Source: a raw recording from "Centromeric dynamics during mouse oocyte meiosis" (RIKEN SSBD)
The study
A collection of raw confocal time-lapses of mouse oocytes in meiosis, made to follow SUMO, PIAS ligases, Sgo2 and PP2A at centromeres, and centromeric cohesion.

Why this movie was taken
It is one of several recordings of oocytes expressing PP2A-B56-mNeonGreen; the file name suggests it belongs to a supplementary figure, S2B. It was not chosen for what it shows and may be uneventful. Green is the PP2A-B56 fusion (a phosphatase with its B56 regulatory subunit); magenta is H2B-mCherry, marking chromosomes. It is a single two-colour view, 30 µm wide, 0.068 µm per pixel. There are 234 frames about 4.3 min apart, from 0 to 1002 min after filming began. The meiotic stage at the first frame is not recorded, and no genotype, drug or treatment time is given. Each frame is a maximum projection of 10 planes 2.7 µm apart, so depth is lost and objects at different heights can overlap. Frames are smoothed, gamma 0.8, with one fixed contrast per channel, so a weak channel can show mostly background. Bleaching is uncorrected. Jumps of the whole field are probably the microscope re-centring on the chromosomes.

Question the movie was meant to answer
Where is PP2A-B56 relative to the chromosomes during oocyte meiosis, and does its signal change over time? (Inferred from the record; the authors' exact question is not given.)

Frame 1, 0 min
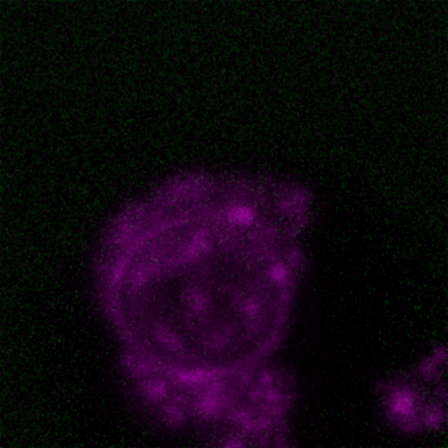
The mouse oocyte is still in prophase I arrest, or only just leaving it, because its chromatin has not condensed into separate bivalents. H2B-mCherry outlines a rounded body with a dark interior about 11 µm across, which fits chromatin wrapped around the nucleolus inside an intact germinal vesicle. The brighter spots on it are probably chromocentres, where pericentromeric heterochromatin clusters, and a separate chromatin clump lies some distance away.

When meiosis resumes, Cdk1 activity normally breaks down this nucleus, chromosomes condense into bivalents, and a spindle forms around them. In anaphase I, separase cleaves Rec8 cohesin along chromosome arms, while Sgo2 recruits PP2A-B56 to keep pericentromeric Rec8 dephosphorylated and uncut, so sister chromatids stay paired until meiosis II. B56-bound PP2A also opposes Aurora kinases at kinetochores, stabilising microtubule attachment.

The experiment asks when and where this phosphatase meets the chromosomes. For now the oocyte keeps it away from them: PP2A-B56-mNeonGreen is faint in the cytoplasm and almost absent from a zone roughly 25 µm wide that contains all the chromatin and extends beyond it. A zone of this size fits the germinal vesicle, so the fusion is probably held out by an intact nuclear envelope, although the envelope itself is unlabelled.

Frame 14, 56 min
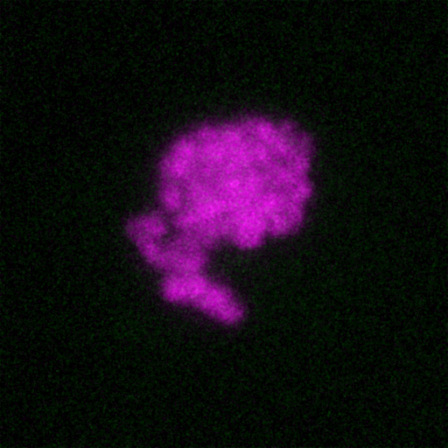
The oocyte has resumed meiosis: its nuclear envelope gives way at about 30-34 min, and its chromosomes then condense and gather into one group. Through 26 min PP2A-B56 stays outside a nuclear zone about 26 µm wide. By 34 min it floods that zone, rises well above the level in the surrounding cytoplasm and is strongest inside the chromatin shell around the nucleolus. The lit zone shrinks by 39 min and fades by 47 min. This sudden entry marks germinal vesicle breakdown. The excess over cytoplasm probably means the former nuclear space still excludes organelles or binds the fusion for a while.

The chromatin shell persists through 34 min. By 39 min H2B-mCherry is far brighter and the ring has shrunk to a few micrometres, and by 47 min it is gone, as expected when Cdk1 activity disassembles the nucleolus. Compaction probably explains most of the brightening, though free H2B-mCherry loading onto chromatin could add to it. The outlying clump appears to join the mass by 47 min. By 56 min a lumpy, roughly 10 µm cluster carries a short tail, with bivalents unresolved. Actin and early microtubules usually gather chromosomes at this stage.

Afterwards PP2A-B56 leaves a diffuse haze over the chromatin, plus one bright spot that recurs from 39 to 52 min and is absent at 56 min. One site is too few for centromeres, and no stable centromeric foci are visible yet.

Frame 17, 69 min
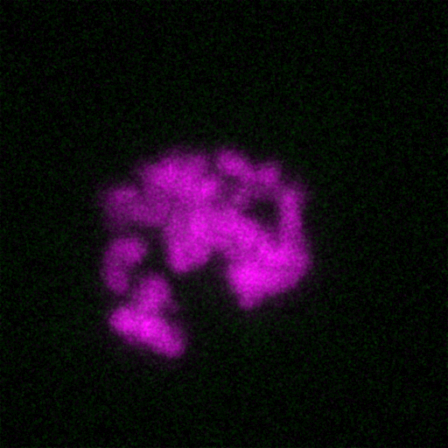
The condensed chromosomes are loosening from their clump and spreading apart, which fits early prometaphase I. At 56 min H2B-mCherry formed an almost continuous mass. Over the next 13 min it breaks into thick lobes and rods, with a deep cleft on the side facing the former tail and, by 69 min, a chromatin-free gap near the opposite edge. The main mass widens from about 10 to 14 µm by taking in chromatin beside the tail, while the whole group spans much the same length.

In other mouse oocytes, microtubules growing among the chromosomes after nuclear breakdown push them outward over a forming spindle, and the gaps probably reflect this. Further condensation, or rotation of the group in projection, could also open them. The tail becomes a curved rod about 5 µm long at 60 min, perhaps one or a few bivalents, then appears to meet neighbouring chromatin.

PP2A-B56 still shows no centromeric foci, so detectable enrichment has not followed condensation.

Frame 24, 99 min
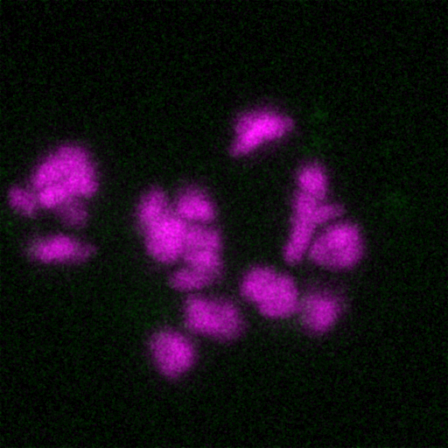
The oocyte is pulling its condensed mass apart into separate chromosomes and small groups, a normal step of prometaphase I. The change is slow until 77 min and then rapid: by 86 min H2B-mCherry shows discrete rounded or rod-shaped bodies. By 99 min the set spans about 24 µm, up from about 14 µm, with a clump on one flank cut off from the central cluster. Only about ten bodies can be told apart, fewer than the 20 bivalents of a mouse oocyte, so several must still be touching or overlapping in projection.

In other mouse oocytes, growing microtubules and chromosome-bound motors push bivalents toward the surface of a spindle ball. That probably drives this spread, while loosening of shared pericentromeric contacts may free them from one another. The scatter in several directions, rather than into two sets, argues against anaphase.

PP2A-B56 still forms no centromeric foci; very faint patches lie beside the outer chromosomes at 99 min, too weak to assign to a structure.

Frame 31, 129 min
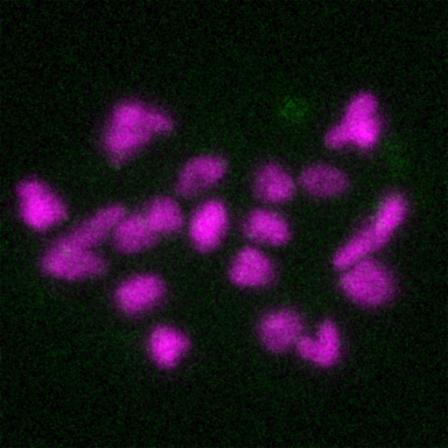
The oocyte has now largely individualised its bivalents and is still in prometaphase I. The central cluster remains a connected chain through 108 min, begins breaking up by 112 min and is mostly separate bodies by 120 min; the flank clump opens out by 125 min. At 129 min roughly 19 or 20 H2B-mCherry bodies can be told apart, close to the 20 bivalents expected, although some still touch or overlap. The whole set widens only slightly, to about 26 µm, so the main change is separation within the group.

Microtubule pushing and further condensation probably free the bivalents from their neighbours. One rod, about 7 µm long at 120 min, could be a bivalent whose homologues are joined near their ends and pulled apart, but two overlapping chromosomes would look similar. No equatorial plate has formed.

PP2A-B56 begins to show a few very faint spots at chromosome edges, about eight per frame and several times denser there than in the nearby cytoplasm. They may be the first centromeric recruitment, but are too few and weak to assign to individual bivalents. A weak haze also fills the region holding the chromosomes, as a forming spindle might. Brighter patches recur beside the outer chromosomes, so they are probably real accumulations; spindle-pole material or aggregates are both possible.

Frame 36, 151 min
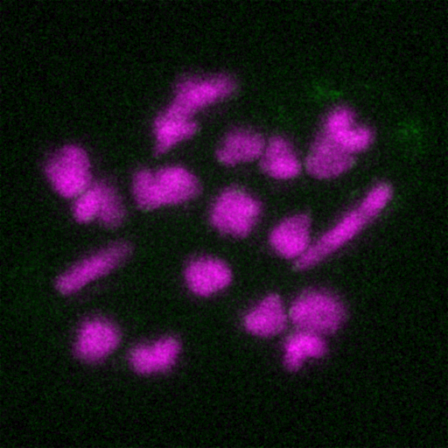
The oocyte is still in prometaphase I, and some bivalents now appear to be under tension while the others keep rearranging. The long rod beside the outer flank moves as one continuous body and lengthens from about 7 to 8.5 µm, mostly by 146 min. This makes one stretched bivalent more likely than two overlapping chromosomes. A second rod, about 6 µm long, separates from its neighbours by 151 min, roughly parallel to the first. Mouse chromosomes have near-terminal centromeres, so homologues joined far from them would extend this way when microtubules pull their kinetochores apart. Reorientation into the image plane could add to the apparent lengthening.

Between 146 and 151 min, the far-flank chromosomes move inward and the set becomes rounder, without forming a plate.

PP2A-B56 now forms more small spots at chromosome edges, about 13 per frame and roughly eight times denser there than in the cytoplasm around them. Individual spots flicker near the noise, but as a population they favour early centromeric or kinetochore recruitment. In other mouse oocytes, PP2A and Sgo2 at centromeres rise from early to late prometaphase I (PMC12436617). The fusion also remains in diffuse patches that travel beside the outer chromosomes, perhaps microtubule-organising material.

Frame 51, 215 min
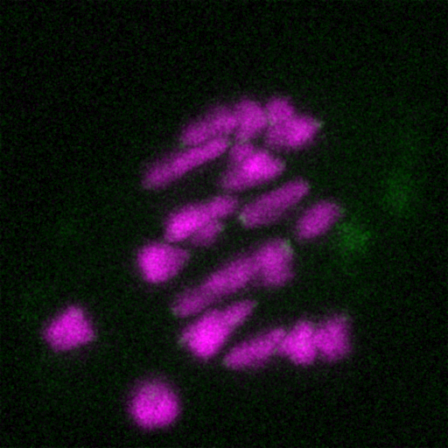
The oocyte is turning its scattered bivalents into a rough equatorial band, and many now appear bi-oriented, with homologues pulled toward opposite spindle poles. Through 172 min the set stays open and irregular. It narrows from 181 min, and by 206-215 min many rods lie nearly parallel, side by side in a band about 18 µm across, their long axes crossing it. This shared direction implies that a bipolar spindle has formed, though no tubulin is labelled. Two chromosomes remain well outside the band on one side, so congression is incomplete and this is still prometaphase I.

PP2A-B56 spots persist at bivalent tips and grow brighter, clearest at 215 min, when about 20 can be separated from noise. Stretched mouse bivalents carry their centromeres there, so this is credible centromeric or kinetochore enrichment; Sgo2 or BubR1 could recruit it. From about 172 min diffuse PP2A-B56 also appears on the far side of the chromosomes, and a weak haze fills the oval between the two sides, as a spindle would. The patches, brighter on one side, therefore look more like pole-associated material than random aggregates.

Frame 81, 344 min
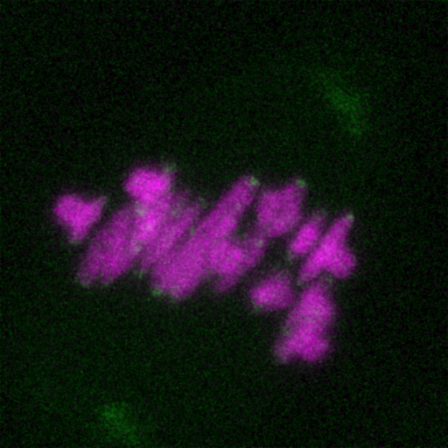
The oocyte has drawn its bivalents into an equatorial band late in prometaphase I, close to metaphase I. Chromosomes still lie outside the main group on both sides at 237 and 258 min, then rejoin it by 280 min. Through 323 min the set remains a loose, rounded array of parallel rods, but by 344 min it is a band about 22 µm long with the rods crossing it. Chromokinesins and balanced pulling on sister-kinetochore pairs probably drive this congression. The late narrowing may also reflect a tilted spindle turning side-on. One end remains ragged, and homologues still appear joined.

The bivalents also gather more PP2A-B56. The number of distinct spots at their tips, facing both sides, roughly doubles from about 20 to nearly 40, and the brightest gain about half again in intensity, while H2B-mCherry does not brighten. This is the pattern expected of centromeres, where the phosphatase could stabilise attachments and protect pericentromeric Rec8. Fainter signal also rises along the chromosome bodies. The two diffuse patches now lie about 26 µm apart, on opposite sides of the band and along the rods' axis, so they very probably mark spindle-pole regions.

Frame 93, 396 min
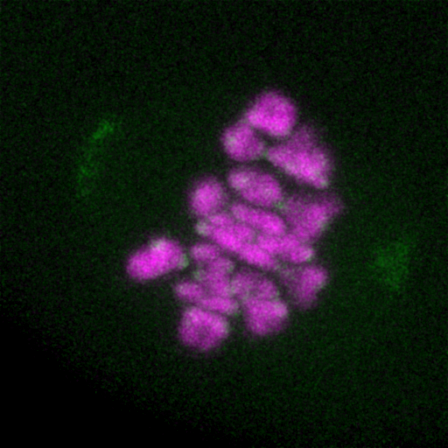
The oocyte's whole spindle is turning, carrying its still-joined bivalents with it. The two PP2A-B56 polar patches and the parallel rods between them swing together by about 100°, keeping their mutual alignment, which strengthens the reading of the patches as spindle-pole regions. One patch spreads into a curved cap from about 361 min, as acentriolar pole material might. Actin forces could be rotating the spindle, but rolling of the entire oocyte is equally possible. The dark oocyte exterior enters the view late, so the chromosomes may also be nearer the cortex.

Alignment remains incomplete: from 378 min several bivalents sit toward one pole, and one is still clearly outside the group at 396 min. Pole separation falls from about 26 to 21 µm as many bivalents look shorter, probably because the spindle tilts, though it could be shortening.

PP2A-B56 keeps accumulating on the bivalents. About 50 spots can be picked out by 387 min, near the 40 sister-centromere pairs that 20 bivalents should carry, and the mean signal over chromatin rises by more than half while H2B-mCherry barely changes. The oocyte may thus be loading its pericentromeres before separase acts. No anaphase separation is visible.

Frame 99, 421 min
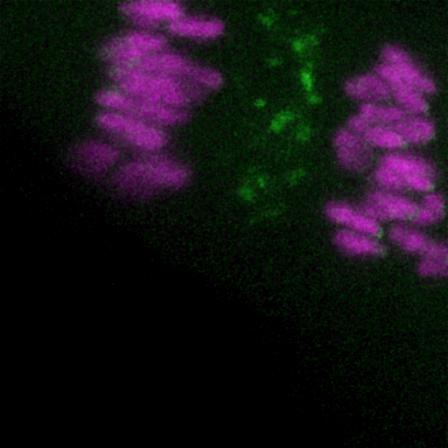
The oocyte has entered anaphase I, splitting its bivalents and sending homologues toward opposite poles. By 413 min most bivalents form an ordered band of parallel rods, but the outlier still sits beside one pole, so anaphase begins with incomplete alignment, consistent with the permissive spindle checkpoint known in mouse oocytes. At 417 min gaps open between two sets, with some rods trailing across; by 421 min they are fully apart, their centres separating from roughly 7 to 17 µm in one interval. Separase has presumably cut arm Rec8, and spindle elongation probably adds to the fast second step. The outlier's fate cannot be followed.

At 408-417 min roughly 50 PP2A-B56 foci mark the chromosomes, and as the sets part they lead at the poleward tips of both, where centromeres should be, so the phosphatase is in place to shield pericentromeric Rec8 when separase acts. By 421 min these foci are fewer and about a third dimmer, while brighter PP2A-B56 foci appear across the chromosome-free midzone. The oocyte may be moving the phosphatase from centromeres to the spindle, although two separate pools would look the same. In other cells the kinesin KIF4A can draw PP2A-B56 to the central spindle (PMC12357305); without a microtubule marker, that location is inferred. No polar body is visible yet.

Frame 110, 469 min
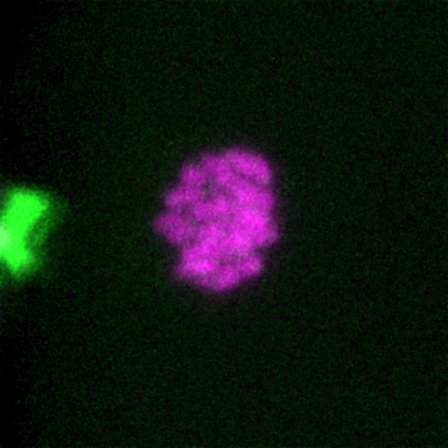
The oocyte is completing anaphase I and very probably extruding the first polar body, as its central spindle is squeezed into a midbody. At 430 min PP2A-B56 forms many foci over a zone about 15 µm across between the homologue sets. By 439 min it is a much brighter, striped band roughly 7.5 µm across, and by 469 min a 6 µm waisted body. Constriction probably bundles the antiparallel microtubules, concentrating PP2A-B56 and perhaps recruiting more, where it could balance Aurora B and other cytokinesis kinases. This supports the earlier midzone reading, although membrane and tubulin are unlabelled.

The chromosomes meanwhile lose most of their PP2A-B56 foci. About a dozen weak ones remain by 430 min, before the chromosomes clump, and by 439 min the brightest have half or less of their intensity at 421 min. Clumping may hide some later, but it cannot explain the early loss. In other mouse oocytes Sgo2 also leaves pericentromeric chromatin at exit from meiosis I (PMC12436617), which could release the phosphatase. A diffuse PP2A-B56 haze stays on the chromatin, so a weak pool guarding Rec8 is not excluded.

The chromosomes still in view probably stay in the oocyte, since the dark exterior flanks the midbody; the other set leaves the field. They gather from separate rods into a clump of about 8 by 10 µm, briefly ring-like at 447 min. One rod stays apart through 460 min, then appears to join.

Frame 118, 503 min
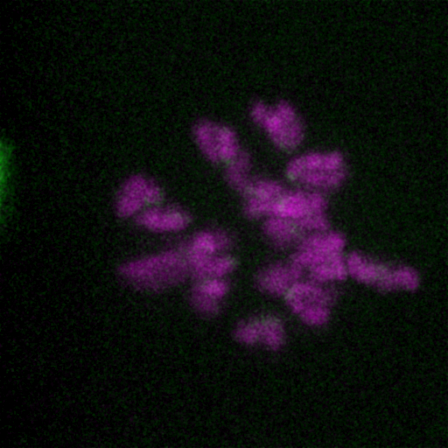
The oocyte is leaving anaphase I and entering prometaphase II, spreading its retained chromosomes without rebuilding a nucleus. The H2B-mCherry clump is still compact at 473 min, puts out single chromosomes by 482 min, is largely broken up by 490 min and is scattered over about 20 by 17 µm by 499-503 min. The chromosomes stay condensed, as expected in mouse oocytes when renewed Cdk1-cyclin B activity skips S phase. A growing meiosis II spindle probably pushes them apart. Several show two lobes, consistent with dyads whose sister arms have come free but whose centromeres remain paired.

PP2A-B56 foci return to the chromosomes at 477-482 min, just as the clump opens. At 482 min the brightest are about twice as bright as in the compact clump, and by 486-503 min roughly 20-30 lie at dyad ends or between lobes, close to one per dyad. Opening of the clump makes them easier to see, but brightening at the same moment suggests that the oocyte is reloading PP2A-B56 at pericentromeres, where it could protect the remaining Rec8.

The PP2A-B56 midbody changes from a waisted body to a broad block by 490 min, perhaps through turning or microtubule reorganisation. Chromatin on its far side at 473-482 min supports a polar-body set there. The midbody then leaves the field, so its later signal cannot be judged.

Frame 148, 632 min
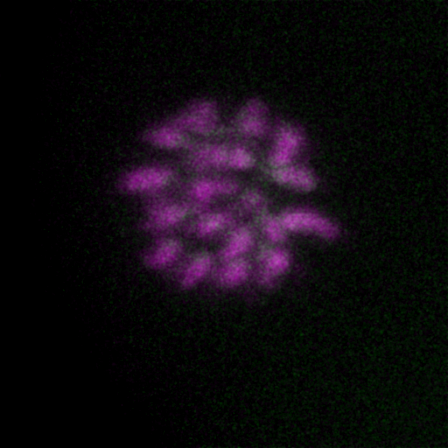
The oocyte is organising its retained dyads into a compact meiosis II array, probably approaching metaphase II. The scattered chromosomes draw in mainly between 503 and 525 min, from about 20 to 15 µm across. By 568 min they form a rounded group of nearly 20 bodies, which keeps rearranging but changes little in extent through 632 min. A bipolar meiosis II spindle is probably pulling the paired sisters toward its equator.

PP2A-B56 builds up on the dyads. Its mean signal over chromatin roughly doubles from 503 to 632 min while H2B-mCherry stays nearly constant and the surrounding cytoplasm dims, so neither better imaging depth nor overlap of the H2B signal explains the gain. It now spreads along whole dyads, with brighter patches near several inner ends, where near-terminal centromeres would lie if the plate were viewed along the spindle axis. A spherical prometaphase group would look similar, and the spindle is unlabelled. In other mouse oocytes Sgo2 returns at high levels as meiosis II proceeds (PMC12436617) and could recruit the phosphatase.

The dark exterior beside the group fits a spindle near the cortex. No anaphase II separation appears; unfertilised mouse oocytes normally arrest at metaphase II through Emi2 inhibition of APC/C.

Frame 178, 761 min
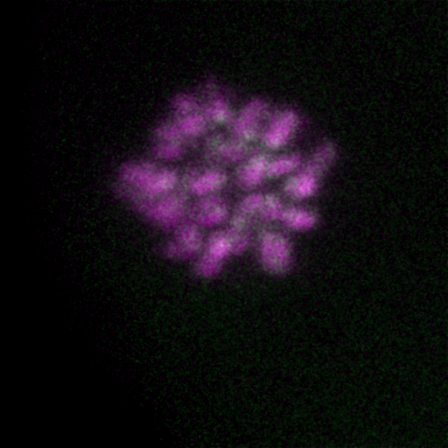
The oocyte is holding its retained dyads in a meiosis II array, still paired and still shifting, with no anaphase II. The group stays about 15 by 13-14 µm and does not split into two sets, as expected if Emi2 is restraining APC/C, although late prometaphase II would look much the same.

At 654-675 min many outer dyads radiate from the group, and PP2A-B56 is relatively strong at the inner ends of several, where centromeres attached to a spindle seen end-on would sit. The group narrows to about 10 µm across at 697 min, then rounds out again by 718 min. At 740 min it briefly surrounds a chromatin-poor centre. A flattened plate rocking with its spindle could give these views, which slightly favours a plate over a sphere, but dyads moving along the spindle could do the same.

PP2A-B56 keeps accumulating on the dyads: its signal over chromatin rises by about half from 632 to 761 min, faster than H2B-mCherry, and relative to H2B-mCherry it is higher in the middle of the group than at the outer tips by 752 min. The phosphatase is therefore not being stripped from paired sisters during this wait. Whether it protects Rec8 is less certain, because other work finds no robust cohesin protection in metaphase II oocytes (PMC12436617).

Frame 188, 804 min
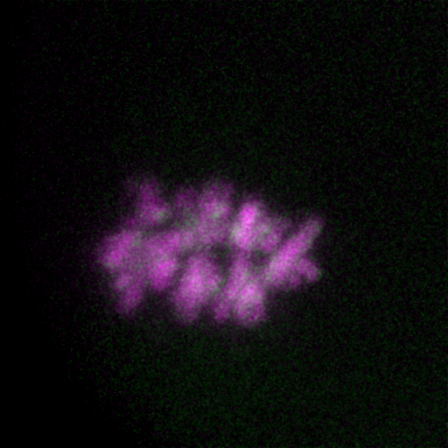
The oocyte still holds its dyads in one meiosis II array, which is probably turning with its spindle. The group narrows from about 14 to 10 µm in one direction while staying about 15 µm long in the other, as a disc tilting away from an end-on view would. The narrowing is not steady: dyads briefly lie almost parallel at 770-774 min, spread back into a radial pattern by 783 min, then flatten from 791 min. At 804 min many point outward from both long sides, around small chromatin-poor gaps near the centre. This further favours a rocking plate over a sphere, although dyads truly congressing could also flatten the group, and drift during acquisition may exaggerate the parallel rods.

PP2A-B56 remains spread over the dyads and is relatively strong at the inner ends of a few outward-pointing ones, notably at 791 min, where their centromeres probably lie. It brightens by about a quarter, but H2B-mCherry brightens nearly as much, as overlapping dyads in a tilting plate would, so little of this gain need be new recruitment. The dyads do not divide into two sets, so anaphase II has not begun.

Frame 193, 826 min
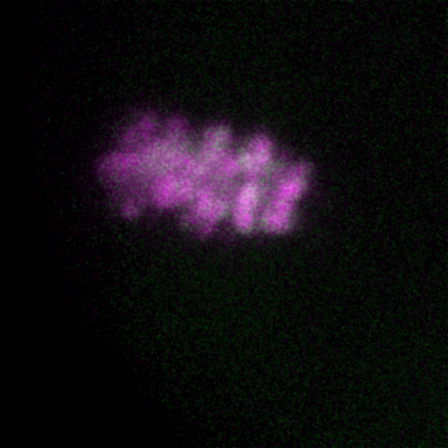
The oocyte still holds its dyads together in one meiosis II array, whose plate is probably turning further edge-on with the spindle. At 808 min H2B-mCherry shows a rosette about 15 by 10 µm, with dyads radiating around a small chromatin-poor centre, as a partly tilted plate would appear. The centre becomes less distinct through 817-821 min with little narrowing, then by 826 min the group flattens to a slanted band about 14 µm long and 7-8 µm across. Most of the flattening comes in this last interval, while the length barely changes, so rotation explains it more simply than congression, although tightening at the equator could contribute.

At one end of the band, two rods lie side by side across it; they could be dyads under spindle tension or arms seen from the side. PP2A-B56 is readily detected but spread over the overlapping chromatin, so its centromeric position is harder to judge; PP2A-B56 and H2B-mCherry both brighten as the plate turns. The dyads have not separated into two sets, consistent with continued arrest before anaphase II.

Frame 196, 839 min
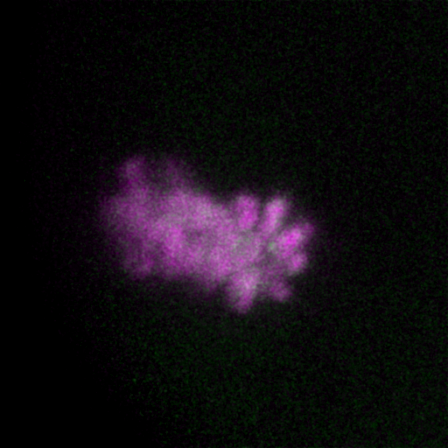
The oocyte still holds its dyads in one meiosis II array, and the plate probably tips edge-on and then partly back. At 830 min long rods lie side by side across one end of a band about 7 µm wide. By 834 min they give way to shorter bodies around a small gap, and by 839 min at least six dyads fan outward from that end. The band stays about 14 µm long and widens only slightly, so a rocking spindle fits better than steady congression. The opposite end stays blurred, probably because dyads overlap there in depth.

Sister separation could also turn long rods into shorter ones, but the bodies radiate from one end instead of forming two opposing sets, so anaphase II is unlikely.

At 839 min a faint PP2A-B56 spot lies near the inner ends of the fanned dyads, where centromeres would sit in this view. Similar weak spots at 830-834 min appear elsewhere and do not last, so this supports a small pericentromeric pool only tentatively.

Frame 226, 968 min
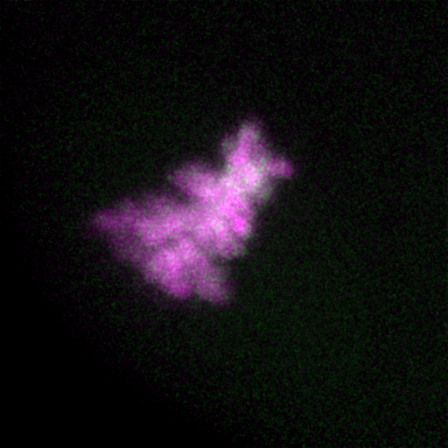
The oocyte still holds its dyads in a single meiosis II array, whose edge-on plate now keeps a nearly constant direction, as expected of metaphase II. Between 839 and 903 min the plate swings by roughly 50-60°, mostly by 860 min, while the dark oocyte exterior beside it also shifts; rolling of the oocyte, or spindle movement along the cortex, could do this. The plate then holds a similar direction, about 13-14 µm long and roughly perpendicular to the nearby cortex. Its spindle would therefore lie parallel to the surface, as is usual in arrested mouse eggs.

Dyad arms splay most at the cortical end, which is about 10 µm wide by 968 min against about 5 µm at the inner end. No second set forms, so sisters remain together, consistent with Emi2 arrest.

PP2A-B56 signal looks stronger over the chromatin from 903 min, with patches along the plate's middle where centromeres should lie. H2B-mCherry brightens in proportion, leaving the ratio of the two flat from 839 to 968 min. Denser overlap in an edge-on plate and a better-imaged depth therefore explain the gain without further recruitment: the phosphatase appears to have reached a steady level on the chromosomes.

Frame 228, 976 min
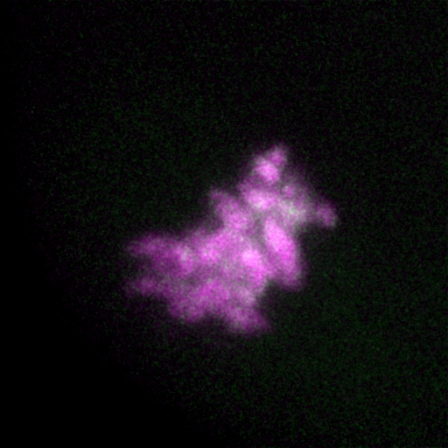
The oocyte still holds its dyads in one meiosis II array, but they separate enough from their neighbours to make the plate look looser. At 972 min short chromosome ends project from the pole-facing side of the inner half. By 976 min narrow gaps open there, and a rod about 5 µm long lies along that edge. The array stays about 14 µm long while its inner half widens to roughly 7-8 µm. Plate tilting, probably with the spindle still rocking, would uncover dyads hidden behind one another; one or two dyads oscillating off the equator could also contribute. The rod alone does not show sister separation, and no second set forms, so anaphase II has not visibly begun.

A PP2A-B56 patch stays among the dyads of the inner end in all three frames and at 976 min lies where H2B-mCherry is relatively weak. Brighter chromatin alone is therefore less likely to explain it, and a centromeric pool is more plausible, though still not proven.

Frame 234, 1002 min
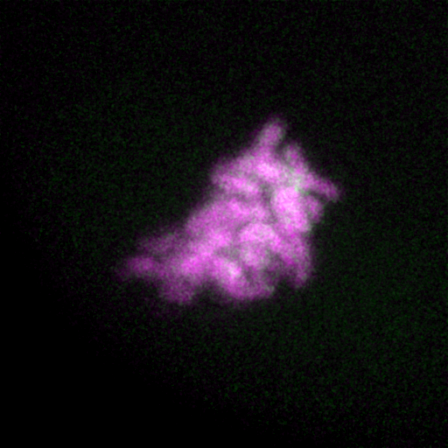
The oocyte ends the recording with its dyads still in one meiosis II array, about 580 min after anaphase I began. No second chromosome set forms, so Emi2-mediated arrest remains the simplest explanation, although the array is still mobile and late prometaphase II is not excluded.

The inner dyads keep turning: the 5 µm rod shortens by 985 min, while neighbours line up as short parallel rods through 989 min. The array tightens into a slanted band at 998 min, then its inner half opens to about 10 µm as the cortical end tapers by 1002 min, reversing the splay seen at 968 min. Length stays near 14-15 µm, so tilting and twisting of the plate with its spindle probably explains this better than sister separation.

A weak PP2A-B56 patch stays with the inner dyads throughout, ending as a small spot between them. Its persistence through these rearrangements supports a chromosome-associated, probably pericentromeric pool that could protect Rec8, but without a centromere marker or clear strengthening, this remains unproven.

